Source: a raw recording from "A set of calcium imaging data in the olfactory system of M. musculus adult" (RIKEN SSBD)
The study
Two-photon GCaMP imaging in living adult mice of olfactory sensory neuron cell bodies, their axon terminals in glomeruli, and mitral/tufted (M/T) cell dendrites and cell bodies. Activity is compared during nasal airflow and during odors at several dilutions.

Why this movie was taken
It is one of a series of repeated trials at different airflow rates (50, 100, 200 and 300 are listed, probably mL/min) in the same-named field, anterior2. This is rate 300, trial 2, filming M/T cell dendrites in glomeruli; the GCaMP variant is not recorded. Both panels show the same 509 x 509 µm field (1.99 µm per pixel). Left: fluorescence in gray, fixed contrast, gamma 0.8, lightly smoothed. Right: dF/F against the mean of 0-9 s, 4 µm blur: black no change, red +30%, yellow +80%, white +150% or more, blue -25%, cyan -50%. There are 104 frames, 0.429 s apart, 0.0-44.2 s of a 45 s recording, as a 3-frame running mean. Airflow times are not recorded; onset near 13 s is only inferred from other sampled trials, and the end is unknown. There is no motion or bleaching correction, and detector offset is not subtracted. Sniffs cannot be resolved; fast flicker or banding may be aliasing.

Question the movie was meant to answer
Does fluorescence in M/T cell dendrites change during nasal airflow at this rate, and if so where, when and in which direction?

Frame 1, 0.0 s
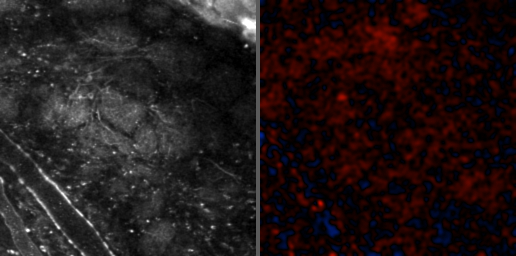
This is the glomerular layer of a living mouse's olfactory bulb, where each mitral or tufted (M/T) cell usually sends one apical dendrite into a single glomerulus and branches there into a tuft. Olfactory sensory axons sharing a receptor release glutamate onto these tufts, while periglomerular and short-axon cells inhibit both the axon terminals and the tufts. GCaMP reports calcium entering the dendrites through synaptic receptors and voltage-gated channels. Several rounded, finely textured glomeruli cluster mid-field, separated by dark gaps and crossed by thin processes, probably dendrites. Large vessels run past them, with dark lumens and bright, beaded walls; the beads may be autofluorescent perivascular cells rather than neurons.

Sensory neurons also respond to pressure in other work, so airflow alone could excite tufts. It could equally recruit inhibition and lower their calcium, and the trial tests which prevails in each glomerulus.

For now the tufts are near rest. Fluorescence sits weakly above the 0-9 s mean across much of the tissue, slightly more over glomeruli beyond the central cluster, away from the large vessels. No glomerulus stands out sharply. This faint excess could be spontaneous or breathing-driven input, or early bleaching and focus drift, since the baseline includes this moment.

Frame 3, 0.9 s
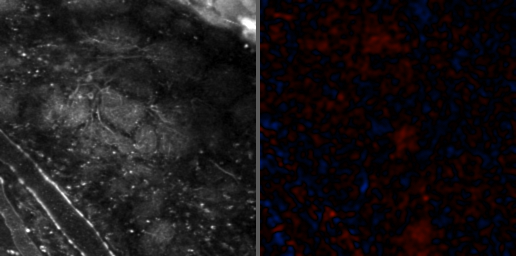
Individual glomeruli begin to separate from the background, well before the inferred airflow onset. The weak excess shared by much of the tissue fades steadily within 0.9 s, while a small round glomerulus at the edge of the central cluster and an isolated one farther out become distinct by 0.4 s and stay weakly above baseline. The glomerulus beyond the other side of the cluster dims but keeps some of its excess.

Sister M/T cells send their tufts into the same glomerulus, share its sensory input and are electrically coupled there, so a patch confined to one glomerulus fits a small, shared calcium rise. Its source is probably spontaneous or breathing-driven receptor input, though these changes are only modestly above the flicker. The broad fade ignores glomerular borders, favouring early bleaching or settling of the recording over synaptic inhibition, although a diffuse fall in neuropil activity remains possible.

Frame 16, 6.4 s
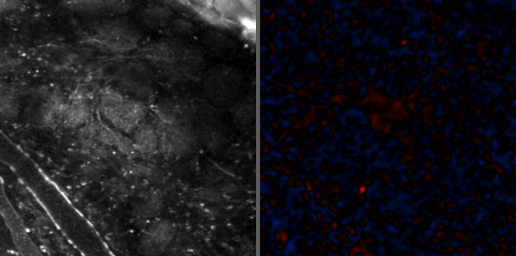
Before the inferred airflow onset, the tufts fluctuate weakly, and different glomeruli do so at different times. The small glomerulus at the cluster edge loses its early excess by 1.7 s, falls slightly below its mean around 3.4 s, then returns near it. The isolated glomerulus also loses its excess and dips slightly. Meanwhile the central cluster dips broadly at 1.7 s and partly recovers by 3.4 s. From 5.6 s its largest glomerulus gains a faint, uneven excess, mainly toward one border, still present at 6.4 s.

These reversals argue against bleaching alone. Each glomerulus serves a different receptor, so separate timing fits independent spontaneous input or local inhibition; breathing-driven calcium, aliased by slow sampling, could also contribute. All the swings are only about 2-5% and barely above flicker. The tissue moves sideways by less than about 0.2 µm in this period, so lateral motion explains little, although a small focus shift could still produce a partial patch. These swings set the resting variability that any airflow response must exceed.

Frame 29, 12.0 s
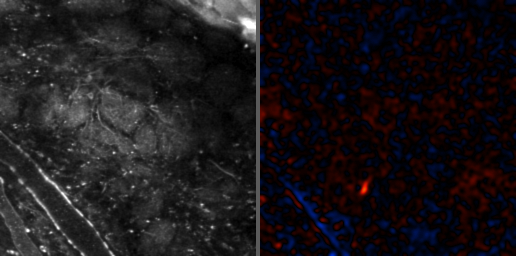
The tufts remain in their resting regime, with calcium rising weakly and briefly in one glomerulus after another. The largest central glomerulus has lost its partial excess by 7.3 s. The small glomerulus at the cluster edge then rises by about 6% as a compact patch around 9.0-9.4 s and is back near baseline by 10.3 s. A patch filling one glomerulus fits a shared burst of spontaneous or breathing-driven input to sister tufts better than a tissue shift, though it barely exceeds flicker.

At 12.0 s a faint excess of a few percent spreads across parts of the cluster and tissue beyond it. It ignores glomerular borders, so it cannot yet be called an airflow response. The large vessel has meanwhile widened by up to about 1 µm, mostly at one wall, while the tissue as a whole has shifted by only about 0.2 µm; this looks more like slow vasomotion than movement of the field.

The sharpest change is a thin streak outside the cluster, about 20 µm long at 12.0 s. A weaker spot at the same place came and went earlier, lasting just three frames (6.4-7.3 s) with no decay. The running mean spreads a single exposure over exactly three frames, so that spot was a flash in one exposure, too brief for GCaMP. A bright cell or particle passing through a small vessel, or a momentary focus jump, is likelier than calcium entry.

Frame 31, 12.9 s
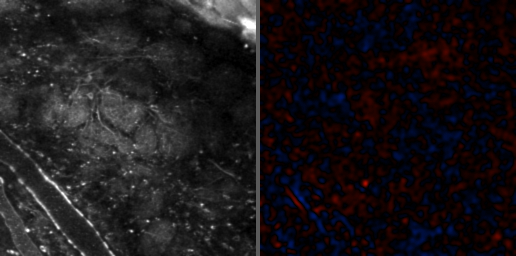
As the inferred airflow onset approaches, tuft calcium still shows no coordinated rise. The sharp streak outside the cluster holds unchanged through 12.4 s and is essentially gone by 12.9 s, leaving only a weak dot beside it. It has lasted exactly three frames at constant strength, as one bright exposure would after a three-frame running mean. A GCaMP transient would decay over several frames, so a cell or particle passing by, or a single-frame focus jump, explains the streak better than calcium in a process.

The broad excess over the tissue fades as well, so it was not the start of a sustained response. Weak calcium signal of 2-4% persists in the largest central glomerulus, while a new patch builds from 12.4 to 12.9 s over dim glomerular tissue beyond the cluster, on the side away from the large vessels. The vessel remains about 1 µm wider than at the start, without any abrupt movement, so local tuft input is possible, perhaps spontaneous. The patch is no stronger than earlier resting swings, and the running mean blurs its onset.

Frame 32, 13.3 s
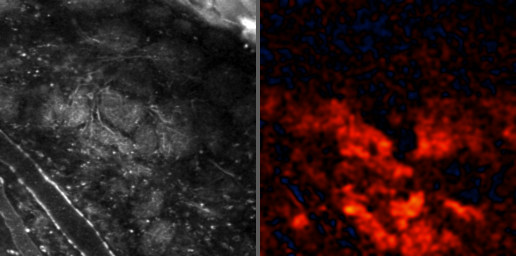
Calcium now rises abruptly and together in many M/T tufts, the first coordinated response of the trial. From near baseline at 12.9 s, several glomeruli on the vessel side of the cluster gain roughly 10-25% within one frame, and the smaller isolated one beyond it gains almost 40%. The running mean thins a one-exposure jump to a third, so the real gain was probably nearer 30-110%. Fine processes also stand out in the raw fluorescence. The vessel and tissue barely move, so movement cannot explain the rise.

The timing fits airflow onset: pressure-sensitive or otherwise air-driven sensory axons probably release glutamate onto many tufts at once, although odor carried in the air, a sniff or an arousal change remains possible.

The far side is still flat, but the response ends along a roughly level line across glomeruli serving different receptors. Line-by-line scanning probably passed the far side before onset; in companion trials the line falls at other heights. The small glomerulus at the cluster edge is different: it stays at baseline although it lies beyond that line, between responding neighbours, consistent with weak input or local inhibition. The largest central one lies partly across the line, so its small change is ambiguous. The patch away from the vessels at 12.9 s did not grow, so it was probably a resting fluctuation.

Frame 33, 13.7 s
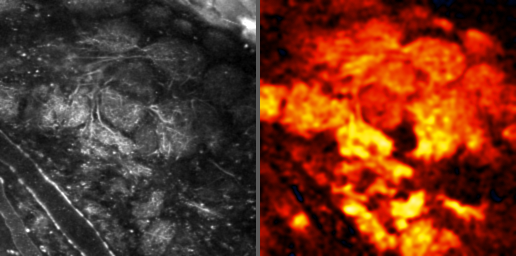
Tuft calcium is now high in most glomeruli, so the airflow response is broad rather than restricted to a few. Glomeruli on the vessel side climb to roughly 50-100% above baseline, and those on the far side, flat at 13.3 s, gain about 40% within this frame. The far side therefore rises almost as fast as the vessel side did, one frame later, as expected if scanning missed the onset there rather than if its tufts were slower. The rises fill individual glomeruli up to their borders while the vessel walls barely change, which favours shared sensory input over movement. Processes converging on the cluster also brighten, so calcium has probably spread into apical dendrite shafts, perhaps through spikes and voltage-gated channels.

The largest central glomerulus does respond, but more weakly, at about 30%. The small glomerulus at the cluster edge gains only about 6%, between strongly active neighbours. Its sensory axons may be less sensitive to airflow, or inhibition may cancel their drive; receptor-dependent mechanosensitivity is known, with airflow exciting sensory axons in only about half of glomeruli in other rodent recordings (PMC13116878). This movie cannot separate the two.

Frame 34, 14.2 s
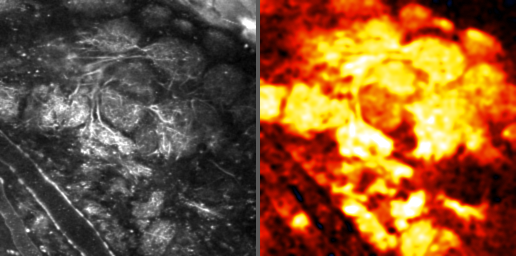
Airflow-evoked calcium keeps climbing in nearly all M/T tufts, and the far side of the cluster has largely caught up. Glomeruli there roughly double their gain, to about 80-100%, while the vessel-side glomerulus joined by the converging dendrites reaches about 120-150%. The isolated glomeruli beyond it rise less than the far-side ones, as expected if they registered the onset one frame earlier; this supports scan order rather than a biological delay. The running mean stretches a sudden onset over three frames, so the real rise was probably faster.

The converging shafts now reach about 80-100%, consistent with strong tuft drive triggering spikes that carry calcium entry along the apical dendrites.

Differences between glomeruli persist. The largest central one reaches only about 50-60%, unevenly. The small glomerulus at the cluster edge gains a weak, patchy signal, perhaps slight activation or out-of-focus light from its neighbours. Weak airflow input or strong local inhibition could explain both.

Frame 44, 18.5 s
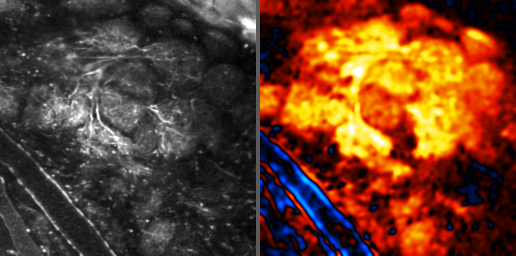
The airflow response peaks near 14.6 s, then relaxes unevenly into a sustained plateau. Many cluster tufts reach about 130-140% above baseline or more, fall to roughly 70-80% by 17.2 s, and still hold about 65-85% at 18.5 s. Continued sensory input, reduced by receptor adaptation or by inhibition of axon terminals and tufts, could explain this; when the airflow ends is unknown. The smaller isolated vessel-side glomerulus drops further, from about 135% to 45%, suggesting a more transient drive there, while the other one halves much as the cluster does. The converging dendrite shafts stay among the strongest signals, consistent with ongoing spiking. The largest central glomerulus peaks near 75% and returns to about 45%. The small one at the cluster edge does respond: it climbs to about 50% at 15.0 s, one frame after its neighbours, then falls to 13%. Late inhibition or brief, weak input could cut it short, and light from its neighbours may add to it.

The large vessel dilates after the tufts activate. From about 15.5-16 s both walls move outward, widening it from roughly 43.5 to 50 µm by 18.5 s, whereas a sideways shift would move both walls the same way. Neurovascular coupling would produce this widening about 2 s after the tufts. Added absorption by blood may exaggerate nearby calcium losses.

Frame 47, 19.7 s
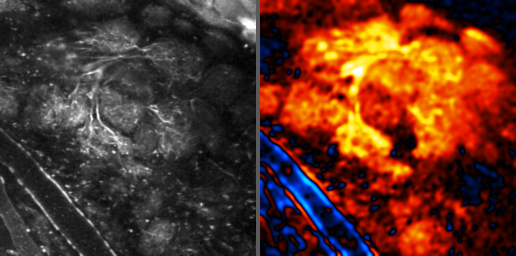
The M/T tufts are relaxing further from their plateau, at different rates in different glomeruli. The large vessel-side glomerulus falls from roughly 70-75% above baseline to about 50%. The glomerulus joined by the converging dendrites falls from about 85% to 60%, and the large far-side one holds near 60-65%. The dendrite junction itself stays above 125%, among the strongest signals. Adaptation of receptor input or growing inhibition, differing between glomeruli, could explain this. Slow GCaMP decay after the airflow ends could also contribute, but would not by itself predict such unequal persistence.

The small glomerulus at the cluster edge is now back at baseline, within about 5%. Patches between the cluster and the large vessel have also lost most of their gain, and a few dip below baseline. Inhibition is possible, but nearby losses could equally reflect blood absorption or focus change.

The vessel reaches its widest, about 50.5-51 µm against 43.5 µm at rest, around 19.3 s, nearly 5 s after the tufts peaked. Dilation continuing while tuft calcium falls is what a slow vascular response to earlier activity predicts. Dendrites stay sharp, so gross defocus is unlikely to cause the decline.

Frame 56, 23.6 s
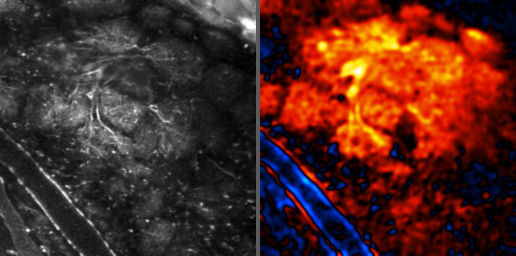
M/T tuft calcium stops relaxing after about 20 s, recovers slightly in many glomeruli around 21 s, then falls again. By 23.6 s many strongly driven cluster glomeruli drop from about 55-70% to 30-50% above baseline, while the isolated vessel-side glomeruli fade to roughly 15-20%. This late, shared decline fits weakening or ending airflow followed by GCaMP decay, although adaptation or inhibition could look the same.

The largest central glomerulus behaves differently. It climbs from under 30% near 20.5 s to about 40% by 21.4 s, together with the small rebound elsewhere, and then holds near 40% as its neighbours fall. Lateral inhibition may be easing, or its own input may be sustained; a small focus change could contribute. The thick junction of the converging dendrites stays above 110%, while its branches fade, suggesting slower calcium clearance or continued spiking. Just beside these dendrites, a separate compact body brightens in the raw fluorescence while the tufts around it fade, so it is probably a cell rather than part of the shaft.

The small edge glomerulus stays near baseline. The large vessel is still about 5 µm wider than at rest, consistent with sustained dilation.

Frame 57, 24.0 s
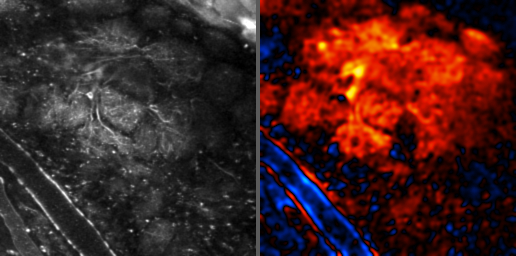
M/T tufts now lose calcium together and faster than before, pointing to a drop in their shared drive. Within one frame, many cluster glomeruli fall from about 30-60% above baseline to about 20-45%, while tissue on the cluster's far flank, away from the large vessel, drops to about 20%. The fall crosses glomeruli serving different receptors, so weakening or ending airflow explains it better than separate local inhibition. GCaMP unbinding and calcium clearance would leave the remaining tail, and the running mean blurs the exact start.

The converging dendrite junction falls from above 110% to roughly 75-100%, and a short, bent dendrite beside the small edge glomerulus also fades. Spiking has probably declined along with tuft input. The compact cell beside the shafts does not join this fall: its raw fluorescence keeps rising as its surroundings dim. The largest central glomerulus slips from about 40% to 30%, less than many of its neighbours.

The vessel narrows by less than half a micrometre and the dendrites stay sharp, so defocus is an unlikely cause.

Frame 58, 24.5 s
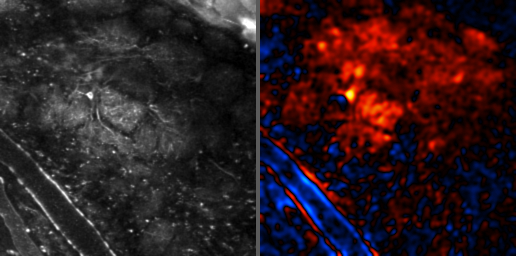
Most M/T tufts lose more than half of their remaining calcium signal within this frame, which strengthens the case that their shared drive has dropped, probably because the airflow ended. Far-side glomeruli fall from roughly 30-50% to 10-25% above baseline, and the vessel-side glomerulus joined by the converging dendrites falls to about 10%. Its shafts, their thick junction and the bent dendrite beside the small edge glomerulus all drop sharply, as expected if spiking stops and calcium is cleared.

The largest central glomerulus is the exception. It holds at about 30%, and over 40% in its brightest parts, right up to its borders, so one of the weakest responders at onset is now among the strongest. Its sister tufts probably have input of their own that outlasts the common drive, or are being released from inhibition by their neighbours.

The compact cell beside the shafts does the opposite of the dendrites: it brightens from about 100% to 120% at its centre. It is roughly 13 µm across and stays in place, so it looks like a juxtaglomerular cell body becoming more active as the tufts fall silent. A local loss develops beside it, but the cell itself has not moved.

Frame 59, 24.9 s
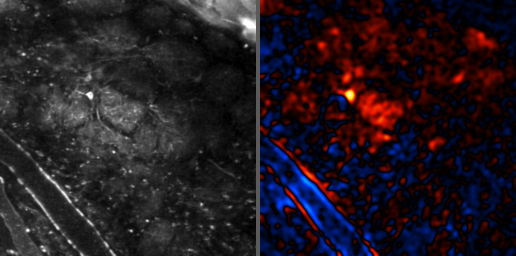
Calcium has now returned close to rest in most M/T tufts, completing a collapse that began about 1 s ago. Far-side glomeruli fall to roughly 3-10% above baseline, and the tissue between them becomes a patchwork around zero. Because the running mean spreads a sudden change over three frames, the true loss of drive was probably sharper, as expected if airflow stopped and GCaMP then decayed quickly.

The largest central glomerulus still holds about 20-30% up to its borders. GCaMP kinetics shared with its neighbours would not explain this, so its sister tufts probably keep receiving input or were released from inhibition. A glomerulus at the far margin of the field also keeps nearly 20%, so the persistence is not unique. The small edge glomerulus stays slightly below baseline in places, but blood absorption or focus could account for that.

The compact cell beside the shafts brightens to about 135% as the dendrites next to it lose nearly all their signal. Its centre has not moved by even a micrometre, so delayed firing explains it better than displacement. The neighbouring loss persists without following the cell.

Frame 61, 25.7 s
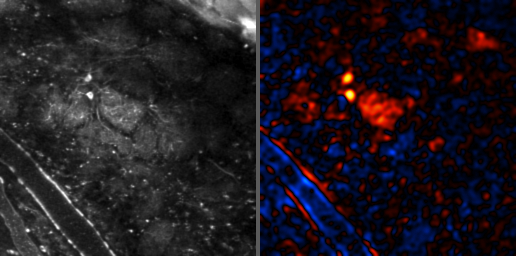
Most M/T tufts finish returning to rest, while a few local sites stay active. The residual signal across the far-side glomeruli breaks up into flicker around baseline by 25.7 s, the expected tail of calcium clearance and GCaMP unbinding after the shared drive falls. The largest central glomerulus still averages about 25%, reaching 35% or more in places, up to its borders with no clear decay, which strengthens the case for continuing input or release from inhibition there. The glomerulus at the far margin of the field also holds nearly 20%.

A second compact cell next to the first climbs from about 45% to 95%, becoming rounder and brighter in the raw fluorescence. At roughly 14 µm it is probably another juxtaglomerular cell body, perhaps a tufted cell, becoming active after the airflow response. Its centre stays put as it brightens, so sideways movement does not explain it, though a change of focus cannot be excluded. A small minority of juxtaglomerular neurons fire at the end of an odor in other work, about 3% of responding cells (PMC3578271); these two could be behaving similarly.

The first cell stays near 125-135%. The vessel is still about 3 µm wider than at rest, consistent with dilation outlasting the tuft response.

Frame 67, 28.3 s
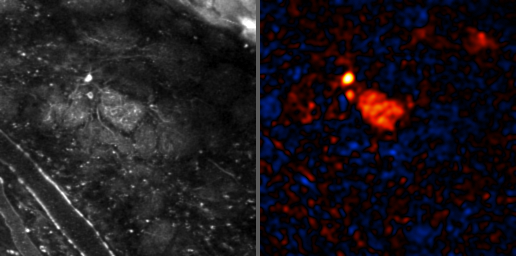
The large vessel now returns to its resting width, while one glomerulus becomes more active. The vessel narrows steadily from about 46.7 µm at 25.7 s to 43.8 µm at 28.3 s, almost its starting width, a few seconds after most M/T tufts fell silent. Both walls move inward, so this is dilation fading after neural demand drops rather than recovery of tissue position.

The largest central glomerulus climbs from about 25% to just over 30% above baseline, with its brightest parts near 45%, up to its borders, as the vessel settles. This makes vascular or focus effects unlikely and favours continuing input or release from inhibition of its sister tufts. The glomerulus at the far margin keeps a weaker excess of about 15%.

The two compact cells change in opposite directions: the second rises to 150% or more, while the first falls from about 125% to 60%. As it dims, the first resolves into a ring around a darker centre, probably a nucleus that excludes GCaMP, which supports its being a cell body. Its decline probably reflects less firing, while its neighbour fires more.

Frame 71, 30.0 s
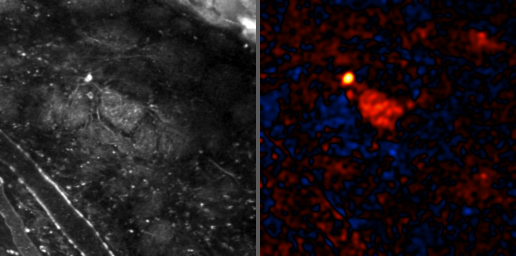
The late response of the largest central glomerulus has peaked and begun to decline. Its tufts average nearly 40% above baseline at 28.8 s, and over 50% in their brightest parts, ease over the next two frames, then drop to about 20-25% by 30.0 s. The fall is shared up to the glomerular border, as expected if common input to sister tufts weakens or inhibition returns, followed by calcium clearance.

The bright compact cell stays near or above 140%, while the ring-shaped cell beside it fades to about 30%. A faint signal now links the bright cell toward the central glomerulus, along what looks like a fine process that is visible in the raw fluorescence. It may be a tufted cell innervating that glomerulus, although blur could bridge the gap. Its soma outlasting the tufts suggests continued firing or slower somatic clearance.

Tissue of the glomerulus beside the ring-shaped cell, strongly driven earlier, slips to about 5% below baseline by 30.0 s. Inhibition after the airflow response could do this, but bleaching or a small focus change remains possible.

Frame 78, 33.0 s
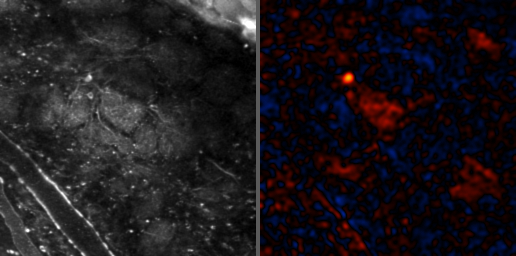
The late, local activity now declines at its original sites while weak calcium signal appears in other glomeruli. Tufts of the largest central glomerulus pause at about 20-25% above baseline until about 31.8 s, then fall together to roughly 10% by 33.0 s. The bright compact cell drops to about 100% by 30.9 s, holds near 90-95%, then falls again to about 70%. Its last drop overlaps the tufts' decline, which fits a tufted cell serving that glomerulus, but its earlier drop does not match, so the link remains tentative.

Two weak patches emerge away from the central glomerulus: one between the cluster and the large vessel, reaching about 15% near 31-32 s, and a glomerulus-sized one beyond the cluster at about 8%. Spontaneous or breathing-driven input to sister tufts could explain them better than renewed airflow, since most glomeruli stay quiet. The patch nearer the vessel recurs at about this time in companion trials, however, so it may be a slow aftereffect of the stimulus rather than chance.

The glomerulus beside the ring-shaped cell remains about 5% below baseline through most of this interval. The large vessel settles slightly below its resting width, by about 0.8 µm, which is a mild vascular undershoot rather than tissue movement.

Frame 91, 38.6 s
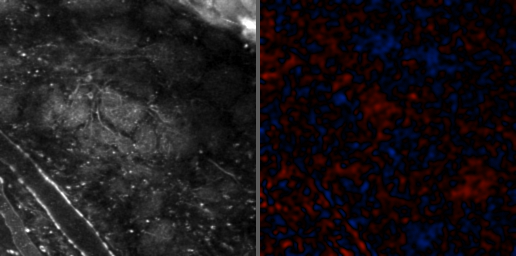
The last airflow-related activity fades, and M/T tufts return to weak, local fluctuations like those before onset. The bright compact cell holds near 60% above baseline until 34.8 s, falls to about 25% by 36.0 s and below 20% by 36.9 s, dimming in the raw fluorescence too. Its firing has probably stopped and calcium has been cleared, although loss of focus could contribute.

The largest central glomerulus declines to about 8%, recovers slightly to 11% at 37.8 s, then drops to about 5% by 38.6 s. The compact cell does not join this small rebound, which weakens the suggestion that it serves this glomerulus, though sister cells could supply the signal. The glomerulus at the far margin of the field loses its lingering excess over the same seconds.

The isolated vessel-side glomerulus rises by about 6% around 36-37 s and is slightly below baseline by 38.6 s, while the one beyond the cluster keeps a faint excess. Such separate timing fits spontaneous or breathing-driven input rather than renewed airflow. Shallow losses on the cluster's far side could reflect inhibition, bleaching or slight focus change.

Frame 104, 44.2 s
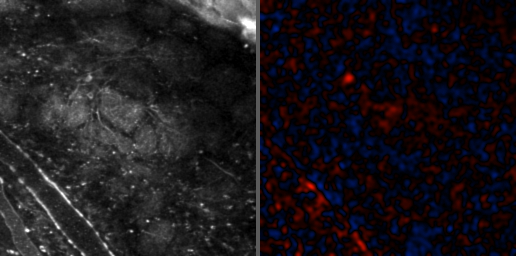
Most M/T tufts end the trial near rest, but the largest central glomerulus is briefly active again. Its calcium rises to about 15% above baseline at 39.9 s, filling it up to its borders, holds near 10% through 40.8 s, then falls by 41.2 s and is nearly gone by 42.5 s, leaving a weak, patchy excess at 44.2 s. This fits a spontaneous or breathing-driven burst shared by sister tufts; renewed airflow would probably recruit its neighbours.

The compact cell that had faded beside the cluster, recognisable by its unchanged position, brightens from 39.5 s and stays at about 25-35% to the end. Its persistence after the tufts quiet keeps their link doubtful. Slight refocusing could contribute, although the vessel width and tissue position are steady. Shallow losses across the cluster around 42.5 s partly recover, so bleaching alone cannot explain them.

Overall, the trial shows a broad, unequal increase in M/T dendritic calcium from 13.3 s, a collapse near 24-25 s probably marking the airflow's end, and no convincing widespread suppression.

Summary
M/T cells send apical dendrites into glomeruli, where sensory axons excite them and local interneurons restrain them; GCaMP reports the resulting dendritic calcium. Until 12.9 s, tufts showed only weak, separately timed fluctuations. At 13.3 s many glomeruli rose together, and by 13.7 s most had joined; the lag on the far side of the cluster probably reflects scan order. Calcium peaked near 14.6 s, with many tufts at 130-140%, and bright dendrite shafts suggested spikes spreading calcium. It then relaxed by about 20 s to an unequal plateau, probably through adaptation or inhibition. The small edge glomerulus responded weakly, late and briefly, reaching about 50% at 15.0 s and returning to baseline by 19.7 s. From about 23.6 to 25 s most tufts collapsed together, probably because airflow ended. The large vessel dilated from 43.5 to about 50.7 µm by 19.3 s and recovered by 28.3 s. The largest central glomerulus, more weakly one at the far margin, and two compact cells stayed active after the collapse, then declined unevenly; weak, local activity remained at 44.2 s.

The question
Yes for this trial, with the cause partly inferred. M/T dendritic fluorescence clearly changes, mainly upward: compare 12.9 s with 13.3-15.0 s. The rise fills most glomeruli and dendrite shafts, persists in many through 23.6 s, and largely disappears by 24.9-25.7 s. Its strength and duration differ: the small edge glomerulus gives only a brief, weak response, the smaller isolated glomerulus falls to a third of its peak by 18.5 s, and the largest central one outlasts the rest. Shallow losses after 25 s show no convincing widespread suppression.

Airflow times are unrecorded, but two other trials at this rate repeat the same onset, plateau and collapse, so the response is locked to the trial rather than to a chance sniff. Single companion trials at 200, 100 and 50 share an onset peak of similar size, averaging 50-60% over the field, while their plateau shrinks with rate, from about 15% to 5% to none, against 21-24% here and in the other trials at 300. The plateau therefore behaves like a response graded by airflow. The opening peak could instead reflect air switching on, odor trapped in the line, or arousal. A no-airflow trial, more repeats and recorded valve times are needed, and the detector offset limits exact amplitudes.

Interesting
1. The largest central glomerulus responds weakly at first, then still averages about 25% at 25.7 s and nearly 40% at 28.8 s while its neighbours are quiet. Both other trials at this rate show the same persistence, and it is much weaker at lower rates. Release from lateral inhibition or prolonged receptor input could explain this. The persistence is clear; the cause is not. Image sensory terminals and tufts together, and block GABA receptors locally.

2. Two compact cells beside the cluster, about 13-14 µm across, brighten as the tufts fall silent (24-28 s), and one brightens weakly again from 39.5 s. Neither moves by more than about a micrometre, and both brighten after the collapse in the other trials at this rate, so I am fairly confident they are cell bodies with delayed or offset activity. Such offset responses are rare but known among juxtaglomerular neurons (PMC3578271). Focus cannot be fully excluded. Volumetric imaging with a static red marker, then targeted recording, would test this.

3. Both walls of the large vessel move outward from about 2 s after the tuft response begins, widening it by some 15%, and it recovers after the tufts do. The tissue shifts by only about a micrometre or less, and the widening is smaller at lower rates (about 5, 3 and 1.5 µm at 200, 100 and 50), so neurovascular dilation is likely; blood absorption may still lower nearby signals. Measure diameter with a plasma dye across airflow rates, with and without glutamate blockade.

